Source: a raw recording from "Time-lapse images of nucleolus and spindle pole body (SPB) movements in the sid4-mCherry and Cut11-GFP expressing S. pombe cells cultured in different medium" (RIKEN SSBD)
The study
Live cells grown in five media (YEA with 3% glucose, used here as the reference; YEA with 0.04% glucose; YEA with 3% glucose and NH4Cl; EMM; EMMG) were imaged to ask how nutrients affect movements in the nucleus. Each medium was imaged on a single day.

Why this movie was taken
It is one of several fields of cells in YEA with 3% glucose plus NH4Cl (dose unknown). Grey is Cut11-GFP, marking the nuclear envelope. There is no red channel, so the nucleolus and spindle pole body named in the archive title have no marker of their own. Cell bodies show only as faint background. Spinning-disk confocal; each frame is a maximum projection of 41 planes 0.2 µm apart, lightly smoothed, so envelopes can look like mottled discs and depth is lost. 512 x 512 pixels, 0.16 µm per pixel. 60 frames, 30 s apart, from 0.5 to 30.0 min after acquisition began; 12 wholly black frames are missing files, not events. Contrast is fixed; bleaching and drift are not corrected. No stimulus during imaging is recorded; temperature and time in the medium are unknown. The field was not chosen for any event.

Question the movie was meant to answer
How do nuclei and their envelopes move or change in shape, if at all, over 30 min in this medium?

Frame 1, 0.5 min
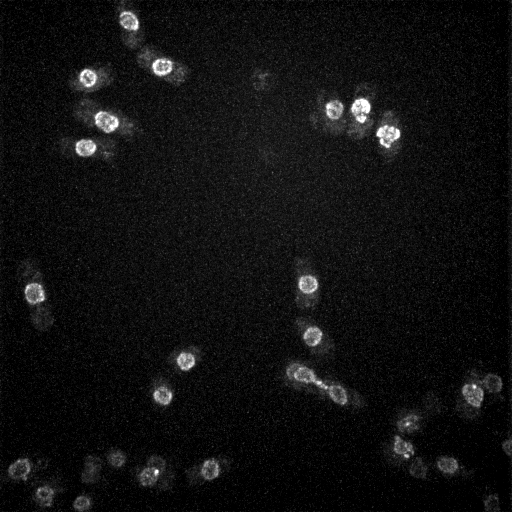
Each fission yeast cell here carries Cut11-GFP, a transmembrane nucleoporin that marks pores across the nuclear envelope and, in other work, also gathers at the spindle pole bodies in mitosis to help anchor them in the membrane. In interphase, microtubule bundles attached to the envelope push against the cell ends and keep the nucleus near mid-cell, tugging it slightly as they grow and shrink. Mitosis is closed: the spindle elongates inside an intact envelope, which stretches into a dumbbell whose bridge is later cut. The movie asks how these movements and shapes behave with added ammonium; one field cannot by itself separate out ammonium's effect.

The population is unsynchronised. Most cells are probably in interphase, with a single rounded, pore-studded nucleus near the cell middle. One cell is in late anaphase: two nuclei have separated along its axis, still joined by a thin, beaded Cut11 bridge; the extra round outline overlapping one of them may be a neighbour's nucleus in projection. Isolated bright spots on a few nuclei could be mitotic pole bodies or pore clusters. Two adjacent cells have brighter, lobed nuclei, one with a bud-like protrusion. This suggests envelope deformation with concentrated Cut11, perhaps from excess membrane, abnormal division or poor health; later frames may show whether it is stable.

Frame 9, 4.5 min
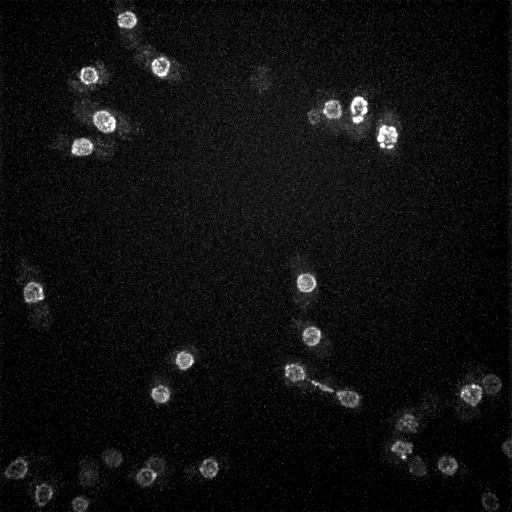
The anaphase cell is driving its two nuclei apart at a fairly steady pace: their centres go from about 6 to 9.6 µm apart in 4 min, roughly 0.8 µm/min. This fits anaphase B, in which midzone microtubules slide apart and grow, pushing the pole bodies outward and drawing the shared envelope into a thinner bridge. Cut11 persists along the bridge's middle but is sparse near one daughter, so that neck now looks detached. In other work, pore-poor stalks flank a pore-rich midzone, which loses pores before it is cut; this gap is therefore probably a stalk, not proof of scission. The extra dim outline stays where it was while that daughter slides onto it, until the two can no longer be told apart. This fits a neighbour's nucleus lying at another depth.

The lobed pair keeps its bright Cut11 clumps while the lobes shift, and one bud persists, so the deformation is lasting but pliable. Most other nuclei stay rounded and in place, their small shared shift being drift. Some Cut11 spots fade while others persist, without visible division.

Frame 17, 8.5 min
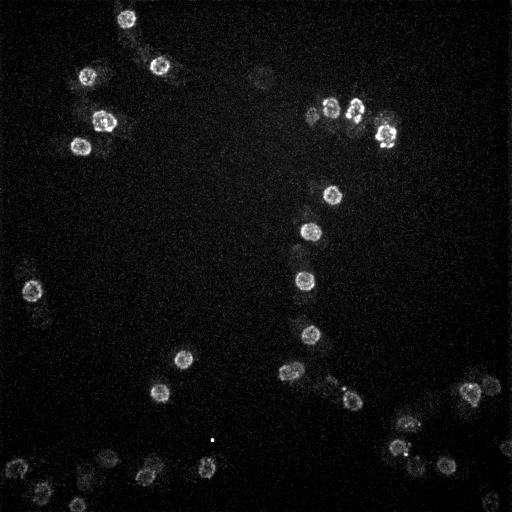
The dividing cell is taking apart its nuclear bridge as anaphase B slows: its nuclei move from about 9.6 to 11.2 µm apart, roughly 0.4 µm/min, or half the earlier rate. The Cut11 bridge still spans the midzone at 6 min, though dimmer, fades over the next minute, and is now only a faint midzone patch and a spot near one daughter. This fits loss of pore proteins from the midzone before separation (PMC8129912), but Cut11 alone cannot show whether the membrane is cut. From 6.5 min the other daughter emerges on the far side of the dim second outline, so the spindle has carried it right across its neighbour's nucleus in projection.

Two round nuclei appear one after the other in formerly empty space, brightening within about a minute with no parent nucleus nearby. Their cells probably settled or tilted into the imaged depth, so this is not division.

The lobed pair keeps remodelling: one bud merges into its nucleus and re-forms, while the other nucleus keeps small beads at its base. One formerly oval nucleus in another cell has become bilobed, and another has developed a pointed end, perhaps from microtubule forces or slack membrane. Most others remain rounded and in place.

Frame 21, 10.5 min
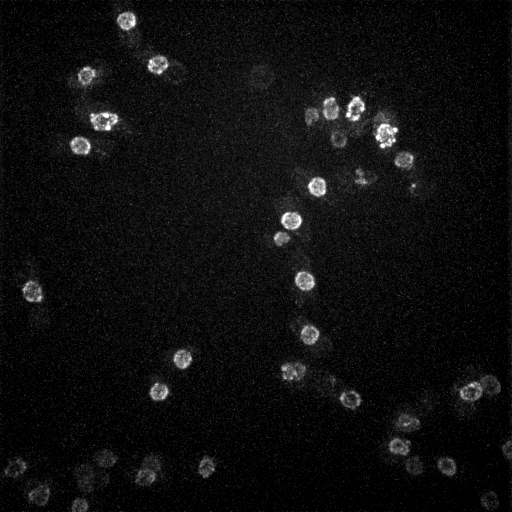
The dividing cell appears to have passed the end of anaphase B. Its nuclei are farthest apart, about 11.5 µm, at 9.0 min, then close to about 10.7 µm by 10.5 min, with both moving inward. The Cut11 beads beside one daughter, two of them at 10.0 min, are gone or merged by 10.5 min, leaving only a trace of the bridge at the midzone. The spindle has probably stopped elongating and begun to disassemble, letting the nuclei settle back, although neither it nor membrane scission is marked.

Two round nuclei travel about 3 to 4 µm, fastest in the first 30 s. Their faint cell bodies move with them, so whole cells are being displaced. Several dim nuclei and irregular Cut11 clusters appear nearby, which fits neighbouring cells settling in and perhaps pushing them, not nuclear transport or division.

Envelope deformations differ in how long they last. The pointed nucleus has become a smooth oval, and bright beads beside a nearby nucleus are lost or merge with it, so those changes are reversible. The bilobed nucleus instead widens slightly, with Cut11 concentrated at its corners, and one of the lobed pair now carries beads along its side as well as its base. Varying membrane tension or slack could explain both, but Cut11 cannot identify the cause.

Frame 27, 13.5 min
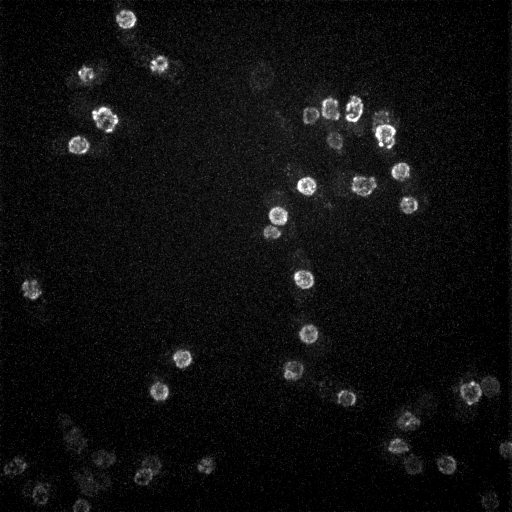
The daughter nuclei keep settling inward after anaphase: their separation falls from about 10.7 to 10 µm, as the far daughter moves inward by more than the drift. This fits a disassembled spindle, with interphase microtubules probably recentring each nucleus, though neither is marked. A small Cut11 spot stands out at the midzone until 12.0 min, then nearly fades, so a bridge remnant outlives the bridge itself by about 5 min. The near daughter meanwhile shrinks to a bright patch at the edge of its neighbour's dim, stationary ring. It is probably sinking out of the imaged depth, which makes its position, and so the last separations, less certain.

The irregular Cut11 clusters were only parts of nuclei: within about 1 min they fill out into one round and one angular nucleus, as their cells probably settle into the imaged depth. Nearby nuclei shift about 2 µm, two of them in step, so whole cells are still being displaced.

Deformations are easing. The bilobed nucleus throws out small transient buds, then rounds up but keeps a scalloped outline, so its change is also largely reversible. One of the lobed pair loses its side beads but keeps basal ones; the other becomes a smoother oval.

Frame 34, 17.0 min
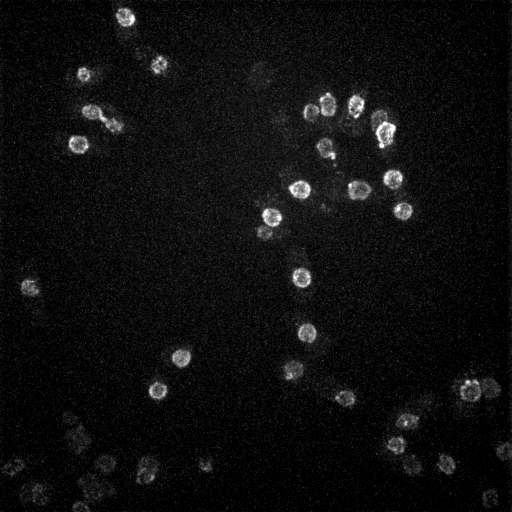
A second cell has entered anaphase. Its nucleus, larger in outline than most (about 14 µm² against a typical 10), is scalloped at 13.5 min, oval by 14.0 min, rod-like by 14.5 min and a dumbbell by 15.5 min. End to end it grows from about 4.8 to 7.5 µm, near 0.8 µm/min, similar to the first cell's early anaphase rate. An elongating spindle is probably stretching the closed envelope, and Cut11 still runs along the short bridge at 17.0 min. The earlier scalloping was therefore probably a prelude to division, perhaps spare envelope, rather than simply an easing deformation.

A dim nucleus, faintly drawn out at one end since about 12 min, grows a distinct short tail from 14.5 min, with a bright Cut11 bead at its tip by 16.5 min and a faint separate speck by 17.0 min. A pulled tether or an envelope bud would fit. No second nucleus is visible, but a sister outside the imaged depth, with the tail as a bridge remnant, cannot be excluded.

One of the lobed pair keeps a basal bead, while the angular nucleus nearby becomes rounder. Several neighbouring nuclei shift 1–2 µm, probably carried with their cells.

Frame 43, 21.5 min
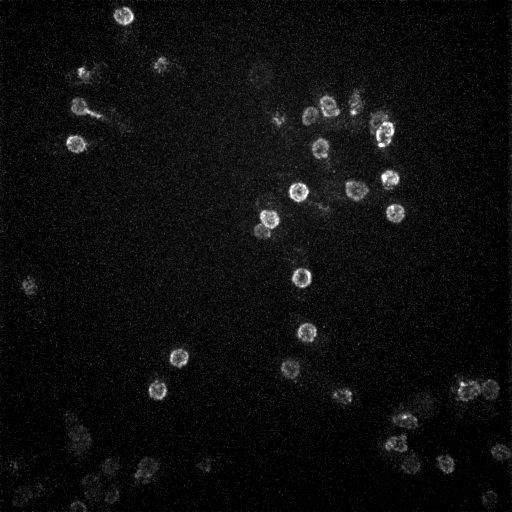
The second dividing cell is in anaphase B: its nuclei separate from about 4 to roughly 8 µm, near 0.8 µm/min and probably slowing toward the end. The spindle is presumably still lengthening inside the drawn-out envelope. Cut11 stays bright along the bridge, from the near daughter to about the midzone, but its far portion and the far daughter become very faint. That daughter was probably pushed beyond the imaged depth, so the asymmetry shows neither unequal pore inheritance nor bridge cutting.

The tailed nucleus loses its tail: the tip bead is still attached at 18.5 min, a line of detached specks remains at 19.5 min, and by 20.0 min the outline is nearly smooth. The tail may have retracted or been shed, as a transient protrusion would be. A broken bridge to a sister outside the imaged depth would look much the same, so this does not settle whether the nucleus had divided.

One of the lobed pair narrows while its basal bead persists. Its partner breaks into dim patches, as several nuclei elsewhere do, probably from leaving the imaged depth rather than envelope breakdown. Most others stay round and in place.

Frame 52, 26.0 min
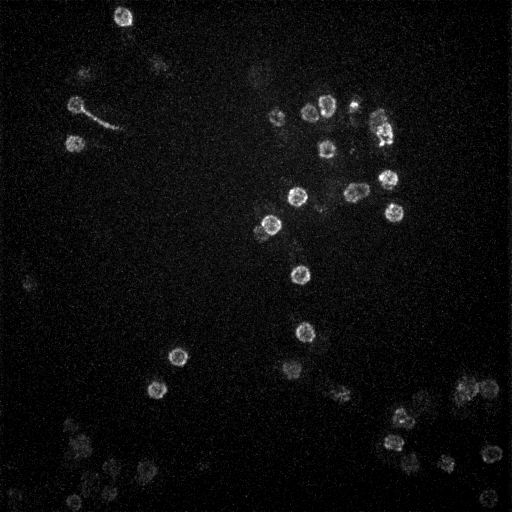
The second dividing cell is still in anaphase B: its Cut11-marked bridge is drawn into a long, thin, slightly curved strand. From the near daughter's centre, the bright part grows from about 4 to 8.5 µm. Some of that gain may be bridge tilting into the imaged depth, and with the far daughter now invisible, I can neither measure spindle elongation nor test the slowing I suggested. Cut11 remains along the visible strand, so pore loss like that in the first bridge has not yet appeared there.

The formerly angular nucleus, broader than most, varies in outline, then is two-lobed by 26.0 min. This could be early anaphase or another reversible deformation; it lacks sustained elongation so far. One of the lobed pair becomes more irregular and shows a second basal bead, so its remodelling continues; its partner has shrunk to one compact Cut11 spot, probably the last part still within the imaged depth. The formerly tailed nucleus moves about 2 µm between 24.5 and 26.0 min while most neighbours barely shift. Microtubule pushing or displacement of its cell could explain this. Most remaining nuclei stay round.

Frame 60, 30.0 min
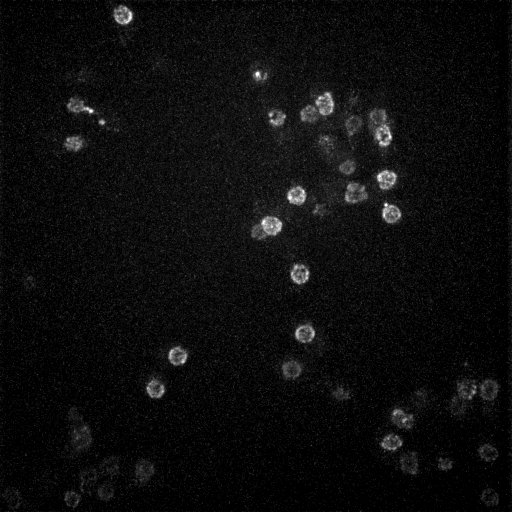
The second dividing cell is now dismantling its nuclear bridge. The Cut11 strand is still continuous but clearly bowed at 28.5 min, as if no longer held taut. It has beaded and begun to gap by 29.0 min, and by 29.5 min only a bright stub on the near daughter, a separate midway spot and a faint trace remain. As in the first cell, Cut11 is lost abruptly after prolonged stretching. Local envelope remodelling, with pore proteins lost or gathered into remnants, would fit; membrane scission remains unproven.

The broad nucleus shortens and becomes squarer instead of elongating, which weakens early anaphase, although the second cell also looked scalloped before dividing. One of the lobed pair merges or loses basal beads and smooths to an oval with a small knob; its partner's last spot disappears. A round nucleus nearby gains a protruding Cut11 bead, perhaps a small envelope bud.

The formerly tailed nucleus moves nearly another 2 µm by 27.0 min, then by 28.0 min is replaced by two dim outlines about 5 µm apart. That is too sudden, and without a bridge, for a nucleus dividing in view; its cell was more probably displaced or tilted. A nucleus with a bright Cut11 spot gradually appears, and others fade or emerge, probably by changing depth. Most nuclei stay round and near their places, so marked reshaping is confined to a minority.

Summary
Fission yeast keep the nuclear envelope closed through mitosis, apart from local openings. In other work, microtubules centre the interphase nucleus, and in mitosis a spindle inside the envelope stretches it into two daughters joined by a bridge, whose midzone loses its pores and opens to split the nucleus (PMC8129912). Here Cut11-GFP shows the envelope, but not the microtubules or spindle.

One cell was in late anaphase at 0.5 min. Its nuclei separated from about 6 to 11.5 µm by 9.0 min, at first near 0.8 µm/min and then more slowly. The Cut11 bridge broke up from about 6 min, and a remnant lasted to 12 min. The daughters settled back to about 10 µm by 13.5 min; one crossed a stationary neighbour's nucleus in projection and then faded, so the last distances are less certain.

A second, large nucleus became bilobed by 8.5 min and scalloped by 13.5 min, then elongated from 14 min into a dumbbell by 15.5 min. Its bridge stayed continuous to 28.5 min, gapped at 29.0 min and was in fragments by 29.5 min.

Elsewhere, two neighbouring nuclei remodelled lobes and beads, though one of them dimmed from about 17 min and was gone by 30 min. Another nucleus grew and lost a tail (about 12–20 min), and most stayed round. Nuclei that appeared or faded probably changed depth with their cells.

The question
Partly answered. Most well-imaged nuclei stay round and end only about 1–2 µm from their starting positions, much of it shared drift (compare 0.5 and 30.0 min). Larger shape changes occur in anaphase (0.5–9 and 14–29.5 min) and in a minority of other nuclei: the lobed pair, the tailed nucleus, a few beaded nuclei, and a broad nucleus that was angular from 11 min and changed outline until the end. Some moves of 2–4 µm (8.5–13.5 min) are whole cells shifting.

Small, fast envelope fluctuations are not resolved: frames are 30 s apart, the projection hides depth, and drift is uncorrected. The second cell's far daughter also faded from view. A reference field without added ammonium also holds lobed and beaded nuclei, so these shapes are not peculiar to ammonium; one field of each cannot show whether ammonium changes how often they occur.

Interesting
1. The second dividing nucleus was bilobed and scalloped minutes before it elongated. Lobes or Cut11 beads also preceded anaphase in nuclei of another ammonium field and of the reference field. This could be spare membrane accumulating before closed mitosis, or early spindle forces. Low to moderate confidence: few cells, and other lobed nuclei in those fields stayed undivided for 30 min. Test: follow many nuclei with spindle and pole-body markers, and measure envelope area in 3D.

2. Cut11 disappeared from both bridges within about a minute, leaving bright remnants. This fits local pore disassembly before the bridge is cut. Moderate confidence in the loss, low in its link to scission. Test: image Cut11 with a second nucleoporin, a membrane marker and a leakage reporter, including in mutants that impair bridge pore disassembly.

3. The lobed pair carried bright beads that moved, merged and re-formed. They could be pore clusters, envelope buds or signs of poor health; in other work, cells lacking Nem1 have a ruffled envelope with Cut11 clusters in mitosis (PMC9018073). High confidence that they are remodelled, low in the cause. Test: correlative electron microscopy, a viability dye, microtubule depolymerisation, and replicate counts with and without ammonium.

